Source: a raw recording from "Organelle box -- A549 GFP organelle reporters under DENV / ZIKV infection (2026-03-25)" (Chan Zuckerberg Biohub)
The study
Live A549 human lung adenocarcinoma cells, each well carrying one GFP-tagged organelle marker, were imaged in 3D every 6 h on a spinning-disk confocal after addition of dengue or Zika virus, or with no virus in two control wells.

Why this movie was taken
It is one of 9 dengue fields of the NPM1 (nucleolus marker) line, all from well C1; the same line was filmed with Zika (9 fields) and uninfected (18 fields). The collection records organelles and cell shape over time; this field was not chosen for what it shows. Left panel: GFP-NPM1, but GFP was not recorded in any of the four frames, so the black panel is missing data, not absent signal. Right panel: label-free phase reconstructed from brightfield, one plane only. Frames are at 0, 6, 12 and 18 h after the first frame; filming began a few hours after virus was added, exact delay and dose not given. 0.353 µm per pixel. No channel shows which cells are infected. Cells can move, divide or detach unseen between frames. No drift or focus correction was added.

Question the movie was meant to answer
Do the number, shape and internal appearance of cells in a dengue-exposed well change over 18 h, and if so when and in which cells?

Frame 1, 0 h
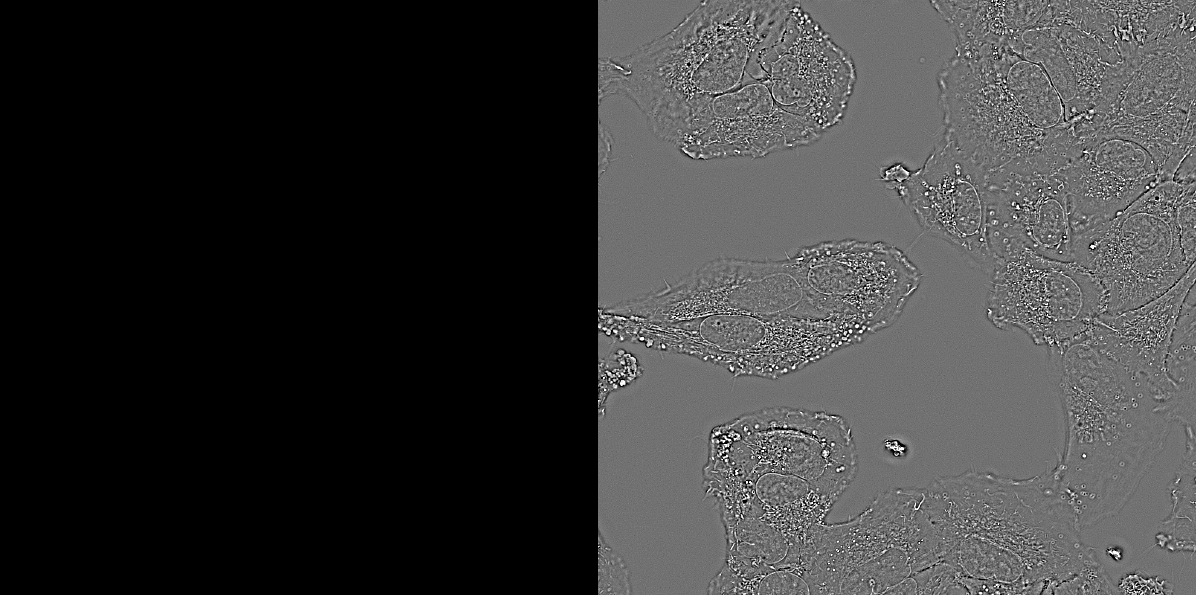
These A549 cells, an epithelial line from a human lung tumour, are still spread, attached and largely intact a few hours after dengue was added. Roughly two dozen cells sit in islands separated by bare substrate, pressed together along shared borders and extending thin margins and fine spikes where they have no neighbour.

Phase contrast comes from differences in refractive index. It shows smooth oval nuclear envelopes, mottled interiors that probably include nucleoli, and a crowd of perinuclear granules and short threads, likely mitochondria and vesicles. Dense round droplets line the free edge of the elongated cell in the close-up and cluster in its neighbour below; they could be lipid droplets or endosomes/lysosomes. Such variation between cells is ordinary in A549 cultures and does not identify infection.

In other work, dengue enters by endocytosis, copies its RNA on remodelled ER membranes near the nucleus, draws on lipid droplets, and releases progeny from roughly a day onward. The movie therefore tests whether cells round up, vacuolate, detach or keep dividing over this early window. A compact, granular body at the field's edge and a few small clumps may be dying cells or remnants, so some loss may predate filming. Without the NPM1 signal, nucleolar state cannot be judged reliably.

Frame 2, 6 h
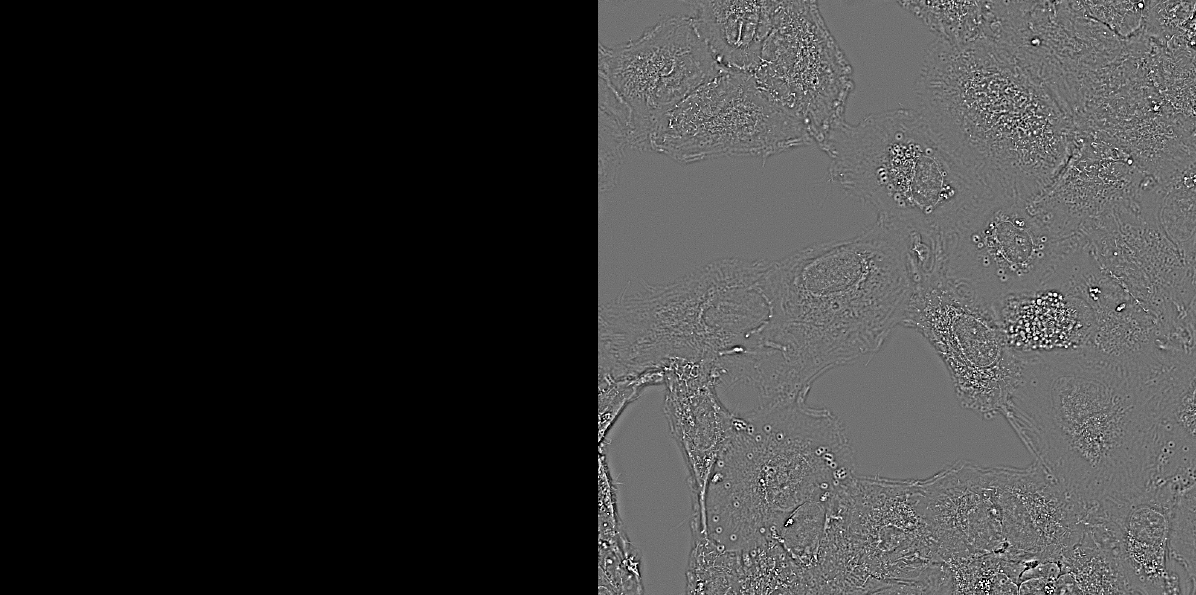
The cells have spread and migrated into open substrate, so islands that were separate at 0 h now touch through broad, thin lamellae, and bare substrate falls modestly, from roughly 36% to 30% of the field. Most stay attached, and there is no sign of widespread rounding or loss. Beside the remaining gap at the lower left, cells are drawn into tapered shapes with smooth concave edges, as expected where actomyosin tension pulls between adhesions. The upper-left island shows one more cell, by division or by arrival from beyond the field. A paired bar-like structure there lies inside a nuclear outline that is still visible, so a nuclear fold or long nucleolus is likelier than chromosomes.

Two central cells, probably the pair at the edge of the right-hand island at 0 h, have broadened and keep round bodies clustered around their nuclei; scattered droplets already lay there at 0 h. Their ringed look is largely a focus effect, since droplets in uninfected cells also turn from solid to ringed at this time point. Near this pair, one cell is packed with bright bodies that hide its nucleus, a stronger change that could be lipid storage, swollen endolysosomes or early degeneration; infection cannot be assigned. Nuclear envelopes fade across the field, as in uninfected wells, which argues for a different focal plane rather than nuclear damage.

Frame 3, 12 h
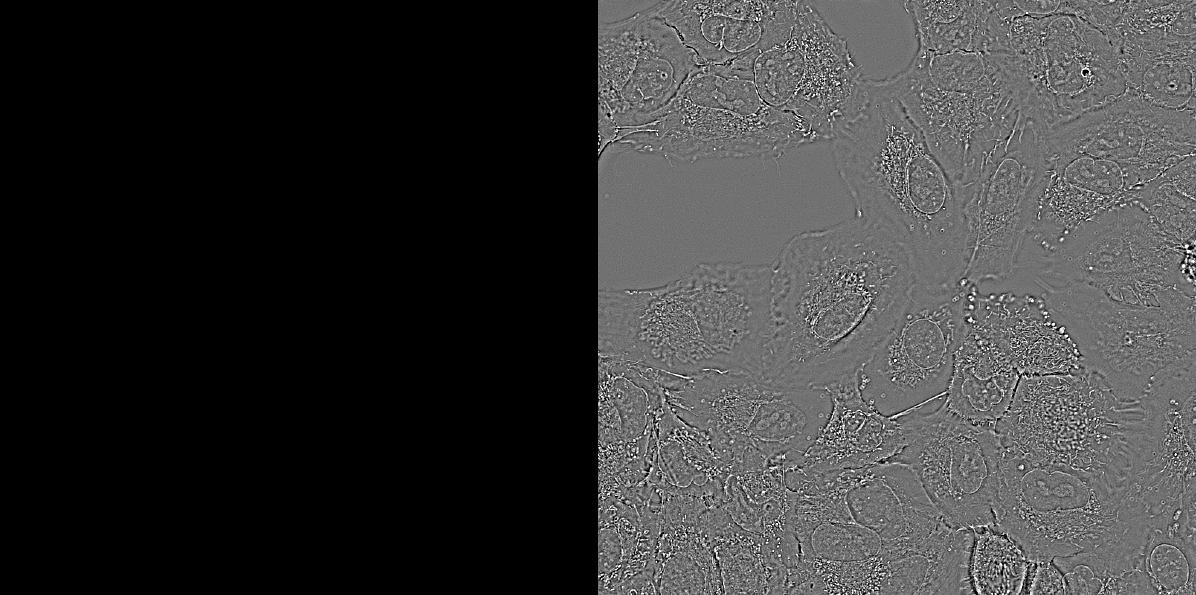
The cells have closed most of the open substrate by spreading, crowding inward and probably dividing. Bare substrate drops from roughly 30% to 12% of the field: the gaps at the lower left and lower centre are now occupied by cells in contact, leaving mainly the upper-left space. About 40 nuclei can be recognised, against about two dozen at 0 h, when envelopes were similarly clear. A rise this large in 12 h probably combines division with cells moving in from outside, and none is caught dividing. Uninfected fields of this line also gain nuclei, so dengue exposure has not visibly halted growth. A stellate cell near the centre is pulled between its neighbours.

Many nuclei again show crisp envelopes, with rounded inner bodies that match NPM1-labelled nucleoli in uninfected cells. Since those wells sharpen too, this is a return of focus rather than nuclear remodelling. One upper-left cell holds a single nucleus with a deep cleft, where the bars lay at 6 h.

The droplet-packed cell at 6 h is no longer evident; nearby, round bodies line one cell's margin, but movement, clearance or defocus could explain this. A thick, contracted cell at the bottom could be entering mitosis or detaching; similar cells occur without virus. A refractile clump at the right edge may be a dying cell. The attached majority show no general cytopathic effect.

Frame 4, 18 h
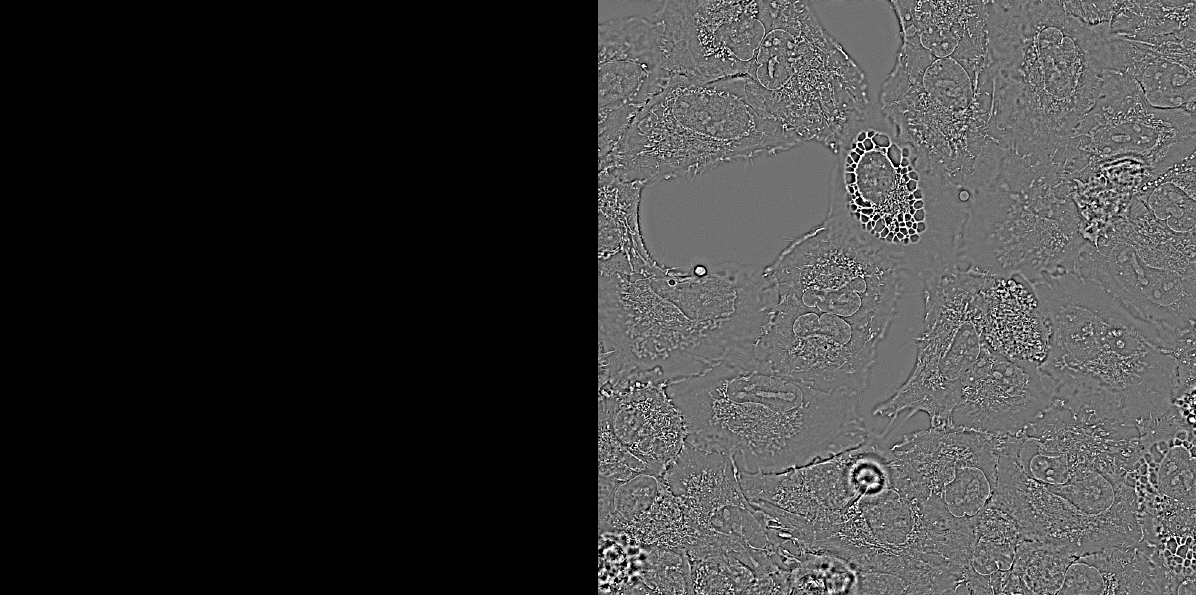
A minority of cells now change sharply while most stay attached and intact. The cell above centre, probably the one with perinuclear round bodies at 6 h and only granules at 12 h, has ringed its nucleus with tightly packed vacuoles, mostly 1.5–3 µm across and up to about 4.5 µm, yet its nuclear outline and thin margin persist. Thin walls and dark, featureless interiors suggest fluid-swollen compartments, such as macropinosomes, endolysosomes or ER, rather than lipid droplets. Similar vacuoles fill cells at the lower right edge, and thick cells at the lower left corner and bottom edge also look riddled with holes. Zika swells the ER into vacuoles in other cells (PMC6971992), but A549 cells all infected with dengue showed no obvious change in shape at 28 h (PMC3966871), and A549 cells can also vacuolate from drug treatment (PMC9267113). Three uninfected fields show no such ringed cell, but nor does a second dengue field, so the cause stays open.

The large cell below, with one nucleus at 12 h, is replaced by two mirror-image, indented nuclei with organelles on opposite sides, probably daughters of a recent division. The total, about 40 nuclei, is little changed.

The stellate cell is gone and a round refractile body lies nearby, perhaps its remnant or a detached cell. To the right, one cell looks crumpled and another is densely packed with granules, suggesting local contraction or degeneration. A narrow strip of bare substrate has reopened near the centre, but the layer shows no general collapse.

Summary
A549 cells form a sheet by spreading lamellae, pulling on adhesions and dividing. Dengue, where it enters, would use their ER membranes and lipid stores to copy its genome (known from other work). At 0 h the cells sat in separate islands, with roughly 36% of the field bare. By 6 h they had flattened and joined neighbours, and by 12 h bare substrate was near 12% and recognisable nuclei had risen from about two dozen to about 40. The count then levelled off, although a mirror-image pair of nuclei at 18 h suggests that division continued.

Individual cells varied in organelle content throughout: droplets were common from 0 h, and one cell was packed with bright bodies at 6 h. The sharpest change came between 12 and 18 h, when a cell above centre became ringed by large vacuoles while keeping its nuclear outline and spread margin. Vacuolated cells also stood at the lower right edge, and perhaps at the lower left corner and bottom edge. Locally, one cell looked crumpled, refractile bodies appeared and a narrow gap reopened near the centre. Most cells stayed attached, so the layer showed no general cytopathic collapse.

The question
Mostly answered for change, not for cause. Cell number and coverage rise, mainly from 0 to 12 h, through spreading, inward movement and probably division. Uninfected fields of the same line also fill in and gain nuclei. The ringed droplets and faint nuclei at 6 h recur in uninfected wells and largely reflect focus. Internal appearance truly changes in a minority: the packed cell at 6 h, and large vacuoles clear only at 18 h. Six-hour gaps make some identities uncertain.

The movie does not show that dengue caused any of this. Infected cells are unmarked and no pre-virus frame exists. Three uninfected fields lacked the ringed, vacuolated cells, but so did another dengue field, and too few fields were compared for a frequency. In other work, fully dengue-infected A549 cells looked like controls at 28 h (PMC3966871). The missing NPM1 signal leaves nucleolar changes untested.

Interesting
1. Vacuoles ring an apparently intact nucleus at 18 h, after only granules at 12 h. They could be macropinosomes, swollen endolysosomes or ER, caused by infection or other stress. The vacuolation is clear; its origin and cause are not. Compare its frequency across all uninfected fields, image the lysosome and ER marker lines, and stain for dengue NS3 or double-stranded RNA.

2. The two indented nuclei at 18 h lie in one broad cell area with no clear border between them. They probably come from a recent division, but incomplete cytokinesis is possible. Similar facing pairs occur without virus. Image every 5–10 minutes with membrane and DNA dyes.

3. Bar-like structures occur inside nuclear regions at 6 h (paired) and 18 h (for example, in the cell below the paired nuclei). They lie within visible nuclear outlines, so condensed mitotic chromosomes are unlikely. The 6 h bars fit the deep nuclear cleft seen there at 12 h; the 18 h bars fit elongated nucleoli, since NPM1 fills similar rods in uninfected cells of this line. Recorded GFP-NPM1 would confirm this, because NPM1 coats chromosomes in mitosis (PMC4032110).

